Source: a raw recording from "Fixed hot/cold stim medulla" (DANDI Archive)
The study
The authors image calcium in live larval zebrafish by two-photon microscopy while the water flowing past is warmed and cooled, to learn how neurons of the medulla represent hot and cold.

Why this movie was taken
It is one of many optical planes recorded one after another, each during its own run of the same temperature sequence, to sample neurons through the hindbrain. This is plane index 16 of fish 71 (6 days post fertilisation, nac -/-; Elavl3-H2B:GCaMP6s). The field is aimed at the medulla and may include neighbouring regions. GCaMP6s sits in neuronal nuclei: each small spot is a nucleus, brighter when its neuron is active. One grey panel; 171 frames, each a 6.3 s average, 0-1068 s; 0.893 µm per pixel. Approximate water temperature: 24.6 °C to 40 s; 21.0 by 92 s; 23.8 to 150 s; 27.6 to 206 s; 30.4 at 232-325 s; cooled to 20.8 by 437 s and 19.4 by 509 s; 24.6 by 635 s; 29.9 to 743 s; 24.2 by 889 s; 19.6 by 982 s; 25.7 from 1023 s. Averaging hides fast events; smoothed, with no motion or bleaching correction, so focal drift can mimic brightness changes. Orientation may be rotated or mirrored.

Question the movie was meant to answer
Does fluorescence of nuclei in this plane change with water temperature, and if so where, when and in which direction?

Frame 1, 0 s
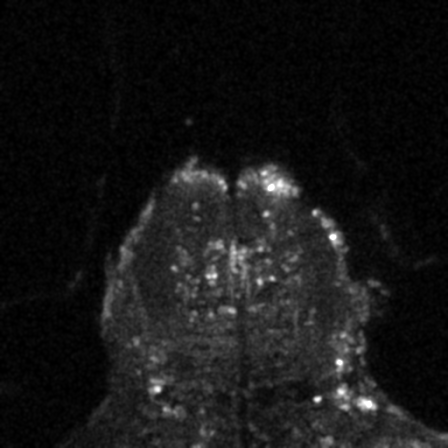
The system is the hindbrain of a 6-day-old larval zebrafish, a small animal whose body temperature follows the water, so its neurons must both detect temperature and keep working as it changes. In other larval zebrafish work, trigeminal sensory neurons pass thermal signals to hindbrain circuits, where some cells rise with heating, others with cooling, and some follow the rate of change; these circuits shape swimming. The experiment asks whether neurons in this plane carry such signals as the water cools and warms around 24.6 °C.

H2B holds GCaMP6s in neuronal nuclei, so each spot reports calcium that reaches the nucleus after firing, with a slow decay. Shallower planes of the same fish show the spinal cord leaving beyond the end with two rounded lobes and the cerebellum near the opposite end, so this is a ventral plane whose lobes mark the caudal edge of the medulla and whose far end is rostral. Nuclei are scattered in paired groups beside the midline, crowd the lobes, possibly including the inferior olives, and line the lateral margins; the dim expanses between them are probably neuropil and fibre tracts.

At the 24.6 °C baseline, brightness is already uneven: one lobe, its lateral margin and clusters near the rostral end stand out. These neurons may be active now, or simply express more indicator; the left-right imbalance may also reflect a tilted plane. One frame cannot separate these, so it serves as the reference.

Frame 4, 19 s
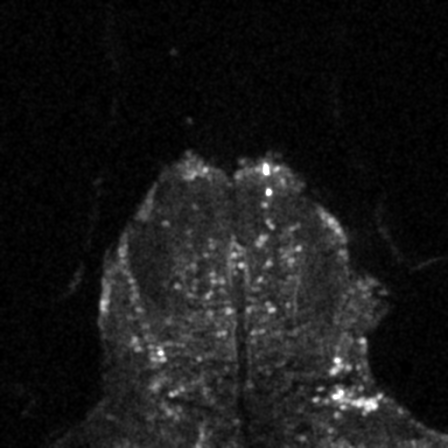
The water is still at 24.6 °C, so nothing here is a temperature response. The brain has most likely shifted through the focal plane, bringing a neighbouring layer of neurons into view. The anatomy itself changes: the dark midline cleft, perhaps ventricle or a cell-poor seam, lengthens between the paired nuclear groups, one lateral margin resolves into two bands, and the crowded nuclei of the bright lobe give way to a chain of separate nuclei running toward the midline groups. Calcium entering nuclei could brighten them, but could not redraw these boundaries.

Most of the shift occurs by 13 s, and the arrangement is similar at 19 s. Two nuclei at the lobe end of the chain stay very bright, from ongoing firing or high indicator expression; the movie cannot yet say which. Lateral clusters near the opposite end also remain bright, so the left-right imbalance persists there.

The 0 s frame is therefore a poor reference; 13-19 s is a better baseline before cooling starts.

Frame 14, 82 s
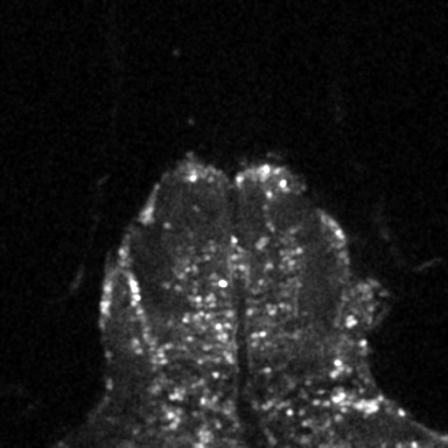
Many neurons brighten together late in the cooling ramp, and most of this is probably population firing. From 75 to 82 s, with the water near 22 °C, nuclei on both sides of the midline, the inner band of one lateral margin, both lobes and the medial nuclei of the lateral outgrowth all strengthen. The imaged depth changed between about 44 and 63 s but is nearly steady from 63 to 82 s, so calcium entry is the better explanation for the late rise, though the redrawn lobe may still reflect slight refocusing. The outer nuclei of the lateral band behave differently: they brighten gradually through the cooling, as neurons following temperature would.

The abrupt onset elsewhere fits a threshold response or a cold-triggered swim or struggle. Yet the inner band and matched nuclei flanking the cleft also flared at 38-50 s, when the water had barely begun to cool, and faded by 57-63 s. Their bursts therefore need no deep cold, and part of the rise may be spontaneous or movement-related.

Of the two very bright nuclei of the chain, the one in the lobe stays bright throughout; its neighbour dims from about 50 to 69 s as the depth shifts, so this is weak evidence about its firing.

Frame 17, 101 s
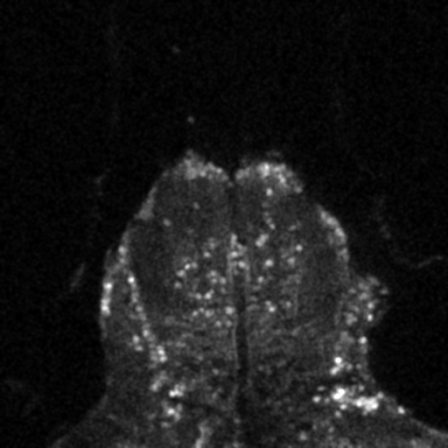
Two groups of neurons now part ways around the cold minimum. Calcium clears from many midline neurons on both sides and from the brightest nuclei of the lobes, beginning by 88 s while the water is still near 21 °C. In the lateral outgrowth, two outer nuclei instead keep brightening, reaching their peak at about 101 s, and the outer lateral band on the opposite margin stays bright; one inner-band nucleus also holds while others fade. The midline decline before appreciable warming argues for a transient, movement-linked burst or adaptation, whereas the lateral neurons look more like cells that keep signalling while it is cold.

The brightest nucleus beside the cleft drops sharply by 88 s but stays visible in place, which supports a real calcium fall, while a neighbour brightens at 88 s and then fades, so firing is not uniform across the group.

A focal shift probably adds to the midline loss: nuclei farthest from the lobes give way to faint transverse streaks, and the lobes again look like crowded, dim nuclei. The rostral lateral clusters are bright throughout, but one outlying nucleus there was dim before the cooling and is strongest near 88 s, so not all of that brightness is constant.

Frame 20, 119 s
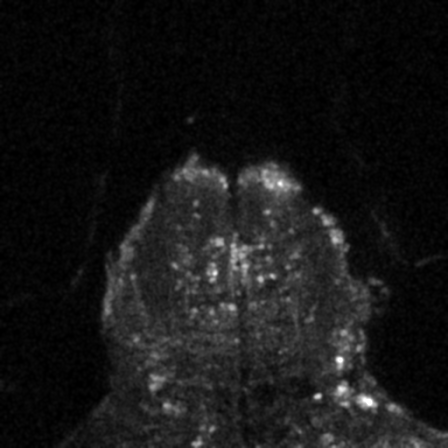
The water warms through roughly 23 to 23.6 °C, but the main event is a displacement of the brain through the focal plane. It builds from about 100 s and completes abruptly between 113 and 119 s. The dark midline cleft largely closes, the inner lateral band almost vanishes, the ring of nuclei beside the midline is replaced by a different cluster, and the lateral outgrowth loses most of its nuclei along with its shape. Falling calcium could dim neurons but could not rearrange tissue. The crowded lobe and merged lateral margin recall the layer described at 0 s, so the brain has moved back toward it. Other planes of this fish, recorded in separate runs, shift at the same phase of the temperature sequence, so the preparation or tissue probably deforms as the water warms; a spontaneous movement would not repeat so precisely.

The outer outgrowth nuclei fade from their 101 s peak by 113 s, before the jump completes. Because depth and warming change together, this may be cold-active cells falling silent or cells leaving focus. The inner band's disappearance is equally ambiguous, and bright pairs beside the midline at 119 s may simply be different neurons.

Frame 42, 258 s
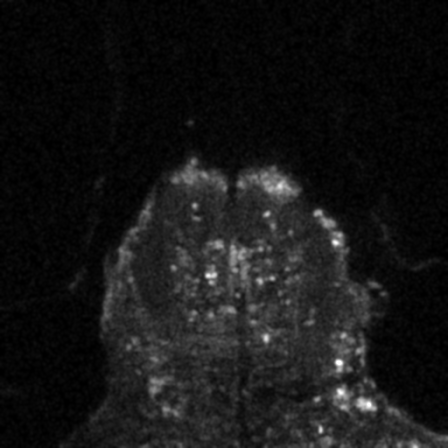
Most neurons in this plane do not visibly track the roughly 7 °C warming: the midline groups, lobes and lateral clusters keep nearly the same brightness and arrangement into the warm plateau, so the depth is fairly stable.

One neuron at the lateral margin, on the dimmer lobe's side, does respond. Dark at 119-157 s near 24 °C, its nucleus flares at 163-170 s as the water passes about 26 °C, stays bright to 188 s, fades by 201 s while the water holds near 27.6 °C, and brightens weakly again at 232-245 s as the next step reaches 30 °C. Its surroundings hold, so calcium entry is likely. Firing on each warming step and fading on the plateau would suit an adapting, warm-activated neuron.

A nucleus beside the midline, on the brighter lobe's side and toward the rostral end, flashes for single frames at 157, 195 and 214 s and is steadily bright from 232 s. Several neighbours flash with it at 239 s. The early flash came near 25 °C, so spontaneous bursting remains possible. The bright pair in the opposite midline group fluctuates throughout. Next to the bright rostral clusters, one nucleus dims from 144 s to 188 s, perhaps silenced by warming or clearing earlier calcium.

Two nuclei near the brighter lobe flare only around 144 s, during a brief focal excursion, perhaps with firing. The second warming can test these candidates.

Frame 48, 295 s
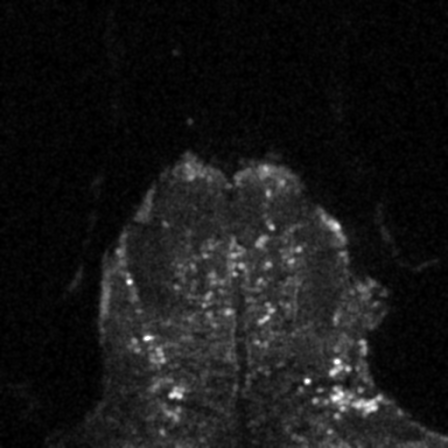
The water holds near 30.4 °C while the brain moves slowly through the focal plane, so the redrawing of the tissue is not a neuronal thermal response. Depth begins to drift from about 240 s, and between 276 and 289 s the change becomes obvious: the crowded lobe gives way to a chain of separate nuclei, the lateral outgrowth regains its nuclei, the inner lateral band returns and the midline cleft lengthens. This resembles the layer seen before the 119 s jump. The gradual course, begun after warming stopped, fits slow relaxation of the preparation better than a struggle.

A cluster in the midline group opposite the brighter lobe and two nuclei farther from the lobes stand out mainly at 283 s. They probably lie at intermediate depths, though brief firing could add to this. Bright nuclei then emerge along the inner band and near the rostral clusters. The inner-band nucleus was equally bright at 44 s in cooler water, so it is not specific to warmth. A small nucleus beside the rostral clusters and one at the rostral foot of the band were dim in this layer at 25-44 s, so warmth or spontaneous firing could have activated them. The outgrowth is uniformly dim, as it was at 24.6 °C.

The candidate nucleus beside the midline and the bright pair were still bright at 270 s. Their loss probably reflects leaving the plane, so neither is confirmed nor excluded.

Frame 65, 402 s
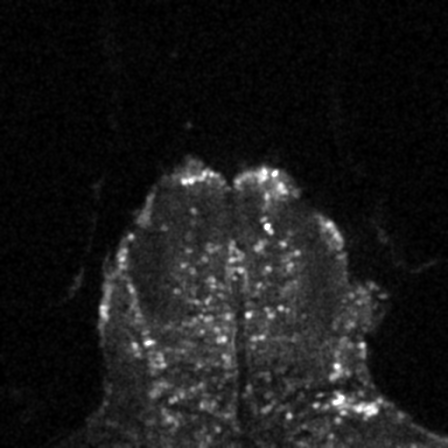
As the water cools from about 30 °C toward 24 °C, neurons in both lobes and on the lateral margin become more active. A few lobe nuclei brighten by 364 s, near 27.5 °C, then more by 383 and 402 s, forming a bright row in the dimmer lobe and a cluster in the other. Two chain nuclei near the midline end of the chain also rise, most clearly from 383 s. On the outer lateral band, one nucleus roughly doubles in brightness from 339 to 402 s, as it also rose gradually through the first cooling. From 364 to 402 s the imaged depth is nearly constant, so much of this rise is probably calcium entry, making these neurons candidates for cooling activation.

Earlier in the interval drift is the main change. Between 333 and 371 s the brain moves to a layer not seen before, beyond the chain layer: nuclei in the triangular group at the end of the midline cleft keep their arrangement but lose nearly half their brightness, and some midline and rostral nuclei disappear. Brightening across that stretch is therefore ambiguous. New midline nuclei and transverse rows at 402 s may be newly focused, newly active, or both. Rewarming could test this: cooling-driven cells should dim without rearrangement of their neighbours.

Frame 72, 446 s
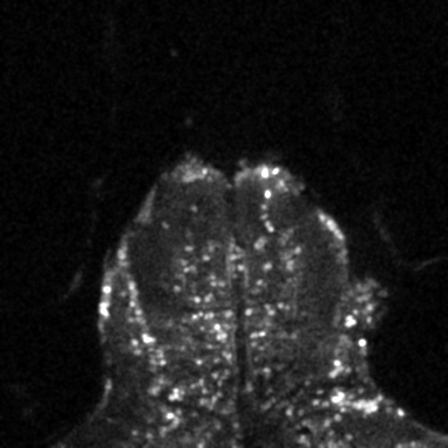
Late in this second cooling ramp, several neuron groups become more active as the water reaches about 21 °C. Midline neurons on the inner-band side brighten from 402-415 s. In the lateral outgrowth, possibly a cranial ganglion, a medial cluster rises abruptly between 427 and 433 s and two outer nuclei follow over 433-446 s; a nucleus at the adjacent margin strengthens over the same period. On the opposite margin, nuclei of the outer lateral band climb to their brightest level, and the inner band also gains signal. The same outgrowth, midline and band groups rose near 22 °C in the first cooling, so this repetition makes them good candidates for cold activation, although cold-triggered movement could recur too.

The lobe neurons diverge. The row in the dimmer lobe fades from about 440 s while the water is still cold, but the two large nuclei of the brighter lobe and upper chain stay bright or strengthen. The fading cells may follow cooling rate, or have drifted out of focus. Drift is contributing, because the chain resolves into more separate nuclei as the pair at its midline end dims, even though the triangular midline group holds position.

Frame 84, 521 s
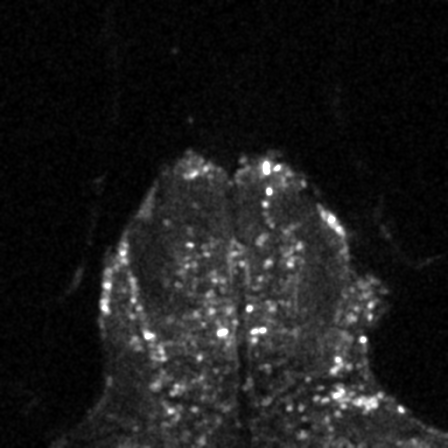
Lateral neurons keep signalling through the long cold period, while neurons beside the midline fire in repeated bursts. On the outer lateral band and at the margin beside the outgrowth, nuclei stay at their brightest from about 446 to 521 s, as the water drifts to its 19.4 °C minimum. Within the outgrowth, the medial cluster is brightest to about 480 s and has largely faded by 490-496 s, but the two outer nuclei remain far above their warm-water level to 521 s. Some cold-activated cells therefore adapt and others respond in a sustained way.

A cluster and a matched pair facing each other across the cleft, plus a single nucleus nearer the lobes, flare together at about 446, 471-484 and 503-521 s, and are strongest at 521 s. Their synchrony suggests a bilateral population, perhaps premotor, driven intermittently in the cold. Matched nuclei in this position also fired at 38 s in uncooled water, so these cells do not encode cold itself. The triangular midline group and chain hold position, favouring calcium entry, but the neighbouring transverse row fades, so slight drift may also sharpen them.

The dimmer lobe flares again at about 471 s and subsides by 503 s, fitting bursts better than cooling rate, since cooling is slow by then. The chain nuclei of the brighter lobe stay bright to the end.

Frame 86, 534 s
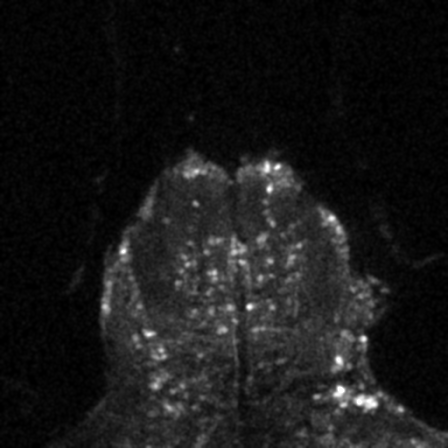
The brain slips through the focal plane again as rewarming begins, with the water already near 21.5 °C, and this cuts off most of the bilateral midline signal. The cluster and pair facing each other across the cleft lose most of their brightness by 528-534 s. By 534 s a faint transverse streak, perhaps a fibre bundle, lies where the pair was. Calcium clearance may contribute, but nuclear GCaMP6s usually decays more slowly, and falling calcium is unlikely to reveal that streak. At the same time the inner lateral band and many rostral nuclei fade, while nuclei around the triangular midline group are rearranged.

The sustained cold-active cells also dim: the two outer outgrowth nuclei hold to 528 s and lose half their signal by 534 s, and the outer lateral band weakens more gradually. This is what warming should do to cold-active neurons, but the shift of layer makes it weak evidence.

The single nucleus beside the cleft dims at 528 s and is bright again at 534 s, so it either fired again or crossed focus. Streaks and loss of midline signal also accompanied rewarming at 101-119 s, and other planes of this fish shift at this same phase, which points to the preparation deforming as the water begins to warm rather than to a cold-evoked movement.

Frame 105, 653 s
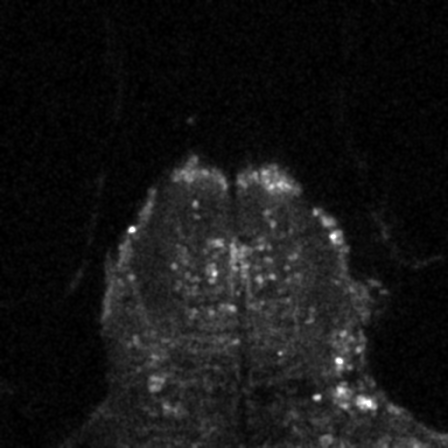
The imaged depth follows the pace of warming as the water goes from about 21.5 to 26.4 °C, and this dominates the interval. While the water warms quickly, from 540 to 572 s, the lobes show crowded nuclei and the inner band is faint. As warming slows almost to a stop, the chain, inner band and outgrowth nuclei return and remain to 641 s. When fast warming resumes, the crowded layer is back by 653 s. Other planes of this fish shift in the same way, so thermal deformation of the preparation or tissue is more likely than posture.

Matched layers allow fairer comparison. Lobe neurons near the midline, and one farther out in the brighter lobe, are bright at 540-572 s (about 22-24 °C) but weaker at 653 s. The nucleus nearest the midline was also dim at 119-132 s in this layer at a similar 23.8 °C, so its activity followed the long cold period rather than temperature alone. A neuron at the outer edge of one midline group flares at 591 s and declines by 616 s among stable neighbours, indicating a real calcium transient. The outgrowth and outer lateral band are dim at 597-635 s, near 24 °C, in the layer where they were bright in the cold.

One lateral-margin nucleus turns bright at 653 s. It lies where a nucleus flared at 163-188 s in the first warming, again near 26 °C, and it was dim in this same layer in cooler water at 540-572 s. That repetition makes it the best warm-activated candidate.

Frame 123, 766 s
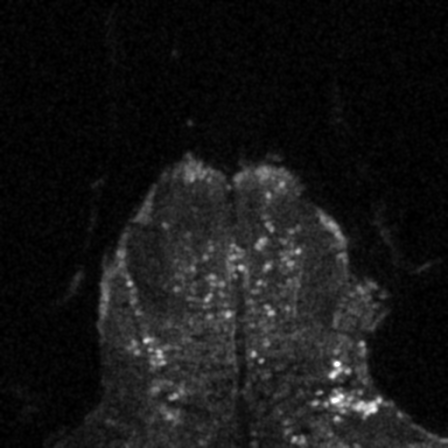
Most neurons again hold their activity nearly constant as the water warms to about 30 °C: through 729 s the midline groups, lobes and rostral clusters keep their arrangement, so the lack of a broad heat response is credible here. The lateral-margin nucleus is the exception. It stays at its brightest through the warming ramp to 691 s, then fades on the warm plateau and is nearly lost in its margin by 729 s. The first warming gave the same order, activity as the water passed about 26 °C and decline while it stayed warm, so this neuron probably signals warming and adapts. Depth drifts slowly as it fades, so some of the decline may be defocus.

Beside the midline, on the brighter lobe's side, one nucleus brightens weakly and briefly at about 710 and 729 s. It lies about where the flashing nucleus of the first warming lay, but it is much dimmer, so this adds little support for warm activation.

The brain then moves in focus, gradually from about 690 s and obviously from 735 s. At 748 s a pair near the brighter lobe flares, as at 144 s, probably marking intermediate depth; by 766 s the chain, inner band, outgrowth and longer cleft return. In both warm periods this drift sets in once warming has stopped, as in other planes of this fish, which fits relaxation of the preparation better than heat-evoked movement.

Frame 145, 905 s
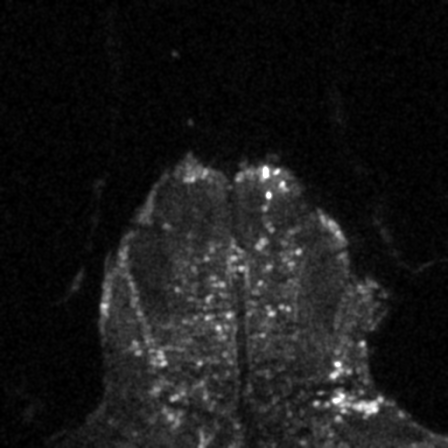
Neurons in the brighter lobe and the adjoining chain become more active as the water cools from about 29 °C to 23 °C. One lobe nucleus strengthens by 836 s, near 25.7 °C. It and several chain nuclei are much brighter at 861-880 s. Depth changes over the same stretch: the layer beyond the chain, in view around 800 s, gives way to the chain layer, and the triangular midline group brightens along with the lobe, so refocusing contributes. Yet at nearly the same depth at 766-773 s, when the water was above 28 °C, the main lobe and chain nuclei were about half as bright while the triangular group was similar. Part of the rise is therefore real. By 905 s the inner chain nuclei dim and lateral lobe neurons brighten, so the cells differ in timing; the other lobe rises only slightly.

Lobe neurons of this side also brightened at 364-402 s. The brightest chain nuclei were strong at 13-44 s near 24.6 °C and through the cold period, and weak near 30 °C, which suggests cells quieted by warmth more than cells driven by falling temperature.

The outer lateral band brightens gradually too, about doubling from 766 to 861 s. Drift removes the inner band's distinct nuclei and a midline pair farther from the lobes. Midline nuclei newly bright at 905 s on the inner-band side may be firing, since midline neurons there also brightened in earlier cooling.

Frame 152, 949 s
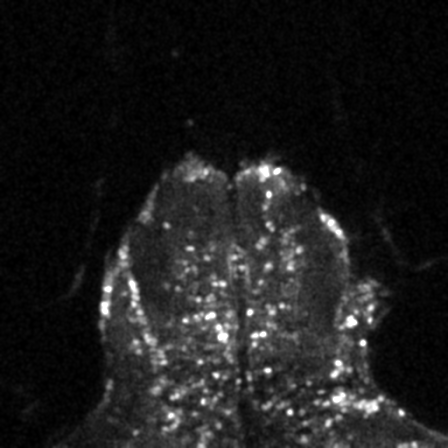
Outgrowth, lateral-band and midline neurons become more active together as the water cools from about 23 to 20.4 °C. Midline neurons on the inner-band side strengthen from 905-917 s, and the outer lateral band reaches its brightest level by 917 s. In the lateral outgrowth, nuclei emerge by 930-936 s, near 21 °C, and a medial cluster is very bright by 949 s, when the inner band also rises. The imaged depth is steady from 905 to 943 s, and the triangular midline group and the chain nucleus nearest it hold position, favouring calcium entry. Outgrowth and outer-band activity has now accompanied all three coolings near 21-22 °C, making this the best-supported thermal response in the plane; if the outgrowth is a cranial ganglion, its cells may be sensory.

Lateral neurons of the brighter lobe fade while cooling continues, consistent with an earlier, transient response, whereas the main chain nuclei stay bright.

A pair across the cleft appears at 917 s, weakens by 936-942 s and returns at 949 s together with its facing cluster, as in the intermittent bursts of the second cold period. A slight focal shift begins only around 949 s and may exaggerate the final jump, along with the many rostral nuclei that emerge.

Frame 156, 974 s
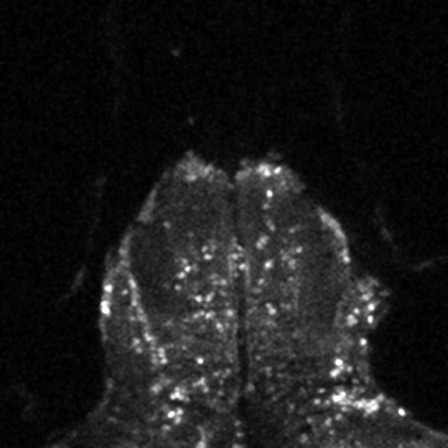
The midline burst ends while the water is still cooling slowly, from about 20.4 to 19.8 °C. The cluster and the pair facing each other across the cleft peak at 949-961 s, weaken by 968 s and are nearly lost by 974 s, so these neurons do not signal cold in a sustained way. A similar fall followed the bursts at 82 s and 521 s, which fits transient, perhaps movement-linked firing.

The lateral neurons behave differently. In the outgrowth, the medial cluster stays at its brightest to 967 s, then dims by 974 s, while the two outer nuclei remain near maximal, as do the outer lateral band and the margin beside the outgrowth. This repeats the second cold period and supports two kinds of cold-activated cell, one adapting and one sustained.

Slow loss of focus probably adds to the midline decline: faint transverse streaks replace midline nuclei and many rostral nuclei vanish, although the triangular group holds. The brain may tilt, moving its rostral end more than its lobe end, so the triangular group is an imperfect control for distant cells. A few outer midline neurons on the inner-band side instead strengthen from 961 s, from firing or refocusing.

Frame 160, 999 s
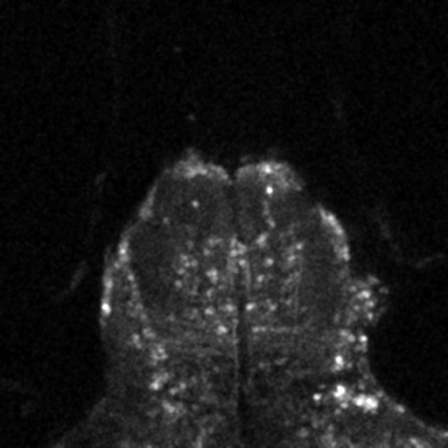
The brain begins to move through the focal plane again as cooling ends and rewarming begins, reaching roughly 21.5 °C, so the widespread dimming is weak evidence for cold-active neurons switching off. Rostral nuclei on the inner-band side fade from 986 s. At 993 s a transverse row, perhaps cells along a commissure, emerges across the midline, and by 999 s the inner band has lost much of its signal while other nuclei appear beside the cleft and inside the dimmer lobe. Calcium clearance cannot draw in a new row. The triangular group and chain persist but soften. The same displacement followed the earlier cold minima, at 101-119 and 528-540 s, and recurs in other planes of this fish, which fits the preparation deforming with early rewarming.

Some neurons still report cold through this shift. One outer lateral-band nucleus stays at its brightest to 999 s, and the two outer outgrowth nuclei remain strong to 993 s, then fall. The medial outgrowth cluster, by contrast, dims by 980-986 s, around the minimum, and the outer midline neurons that had strengthened by 974 s fade gradually. That timing supports adaptation of the medial cells rather than silencing by warmth.

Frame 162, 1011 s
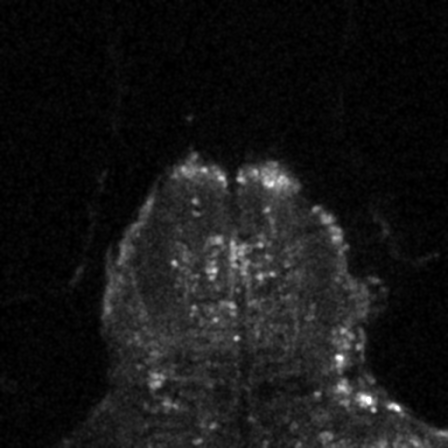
The brain moves back to the crowded-lobe depth as the water rewarms from about 21.5 to 23.6 °C, so loss of outgrowth and inner-band signal cannot be read as neurons silenced by warming. By 1005 s the chain beside the brighter lobe breaks up, the outgrowth loses its distinct nuclei, the cleft narrows and the triangular group becomes a narrow midline column; by 1011 s the inner band is almost gone.

Similar shifts followed the first two cold minima, at 119 s and 534-540 s, about 25-30 s after each. Early, fast rewarming repeatedly brings this layer back, here and in other planes of the same fish, most simply through thermal deformation of the mount or tissue, although a reflex change in muscle tone is not excluded.

Brighter-lobe neurons and one outer midline nucleus on the inner-band side peak at 1005 s and weaken by 1011 s. A row of nuclei across the cleft is likewise brief. Either calcium transients or passage through intermediate depths could explain these. The lobe nucleus nearest the midline was also bright in this layer after the previous cold period, at 540-572 s, so leftover or rebound activity after cold is possible.

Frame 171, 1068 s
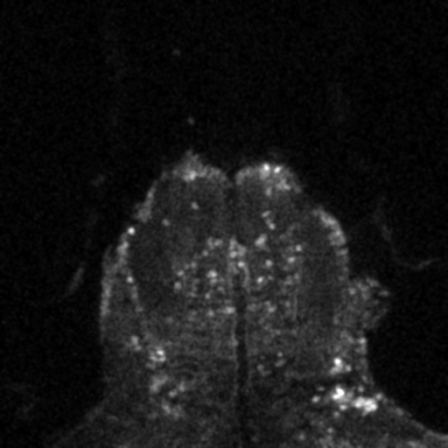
The brain slips back toward the chain-and-outgrowth depth while the water holds near 25.7 °C, as it did each time fast warming gave way to a steady temperature, so this is probably delayed relaxation of the preparation. The crowded layer persists to 1049 s. By 1055 s a pair near the brighter lobe strengthens, as during the earlier shifts at 144 and 748 s, and by 1068 s the cleft is long, the triangular group has reformed, and inner-band and outgrowth nuclei have returned.

Before the slip, one nucleus beside the cleft fades from 1030 to 1043 s, and one on the lateral margin of the dimmer lobe's side brightens at 1037-1043 s among stable neighbours. It lies where the margin nucleus flared in the first and second warmings, again near 26 °C, and it was dim in this layer at 1005-1030 s. The third repetition supports warm activation of this neuron. A nucleus on the opposite margin brightens less, and slight drift could explain it.

The outgrowth is now visible but lacks the very bright nuclei seen at 949 s, and the outer lateral band is also dim. This roughly matched view supports their cold response; most other neurons show no clear thermal tracking.

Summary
In other larval zebrafish work, thermal signals reach hindbrain circuits through sensory ganglia, and neurons there respond to temperature level or to its change. Here, in the ventral medulla, calcium entering neuronal nuclei reports firing, but the brain also moved continuously through the focal plane in step with the temperature cycle. The crowded-lobe layer was in view during and after fast warming (about 119-270, 540-572, 653-729 and 1005-1049 s). The chain-and-outgrowth layer appeared at baseline, on the warm plateau, in the cold and when warming paused (about 13-107, 289-333, 440-528, 584-641 and 846-993 s). A third layer, beyond the chain, came into view while the water cooled from its warm plateaus (about 350-430 and 785-835 s).

Outgrowth, lateral-band and midline neurons brightened as the water fell through about 21-22 °C in all three coolings (75-101, 427-528 and 930-993 s). Outer outgrowth nuclei and the outer lateral band on the opposite margin stayed bright through the two long cold periods, while a medial outgrowth cluster faded within about a minute. Clusters facing across the cleft fired in synchronous bursts. Most neurons barely changed during the warmings.

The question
Largely answered for cold: yes, in a minority of nuclei, and mostly upward. At matched depth in the chain layer, 33 of 341 spots were at least 35% brighter in both long cold periods than at any 24-25 °C or 30 °C view, and none brightened this way with warmth. They lie in the lateral outgrowth, the lateral bands, beside the midline and near the rostral clusters. A few nuclei, including the brighter lobe's chain, were dimmer near 30 °C. For warming, the best candidate is one lateral-margin neuron in the crowded layer: it lit up near 26 °C at 163, 653 and 1037 s, stayed dim in the same layer in cooler water, and faded on the first two warm plateaus. Because depth changes with the cycle, comparing 258 s with 949 s compares different cells; 289-325 s with 471-515 s is fair. One plane cannot say whether these neurons sense temperature or follow movement it evokes.

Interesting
1. *Sustained and adapting cold cells.* The outer outgrowth nuclei and outer lateral band stayed bright to 521 s and about 993 s, whereas the medial outgrowth cluster faded by 490-496 and 974-986 s in water still near 20 °C. If the outgrowth is a cranial ganglion, this could be tonic and phasic cold sensation. Confidence is high for the response and low for cell identity. Hold the water cold, use a sensory-neuron marker, and image volumetrically.

2. *Facing midline clusters.* Neurons on both sides of the cleft burst together at 38, 82, 446, 471-484, 503-521 and 949-961 s, including once before appreciable cooling. They could be a bilateral premotor population recruited more often in the cold. Confidence is moderate for synchrony and low for function. Record tail motor nerves during imaging, then ablate these cells.

3. *Depth locked to the cycle.* The crowded layer returned early in all three rewarmings (119, 540 and 1005 s). Three other planes of this fish, in separate runs, and a second fish followed nearly the same depth course. Thermal deformation of the mount or tissue is the simplest cause; muscle tone is not excluded. Confidence is high for displacement and moderate for cause. Repeat the sequence in paralysed fish, using a calcium-independent nuclear label and beads in the agarose.

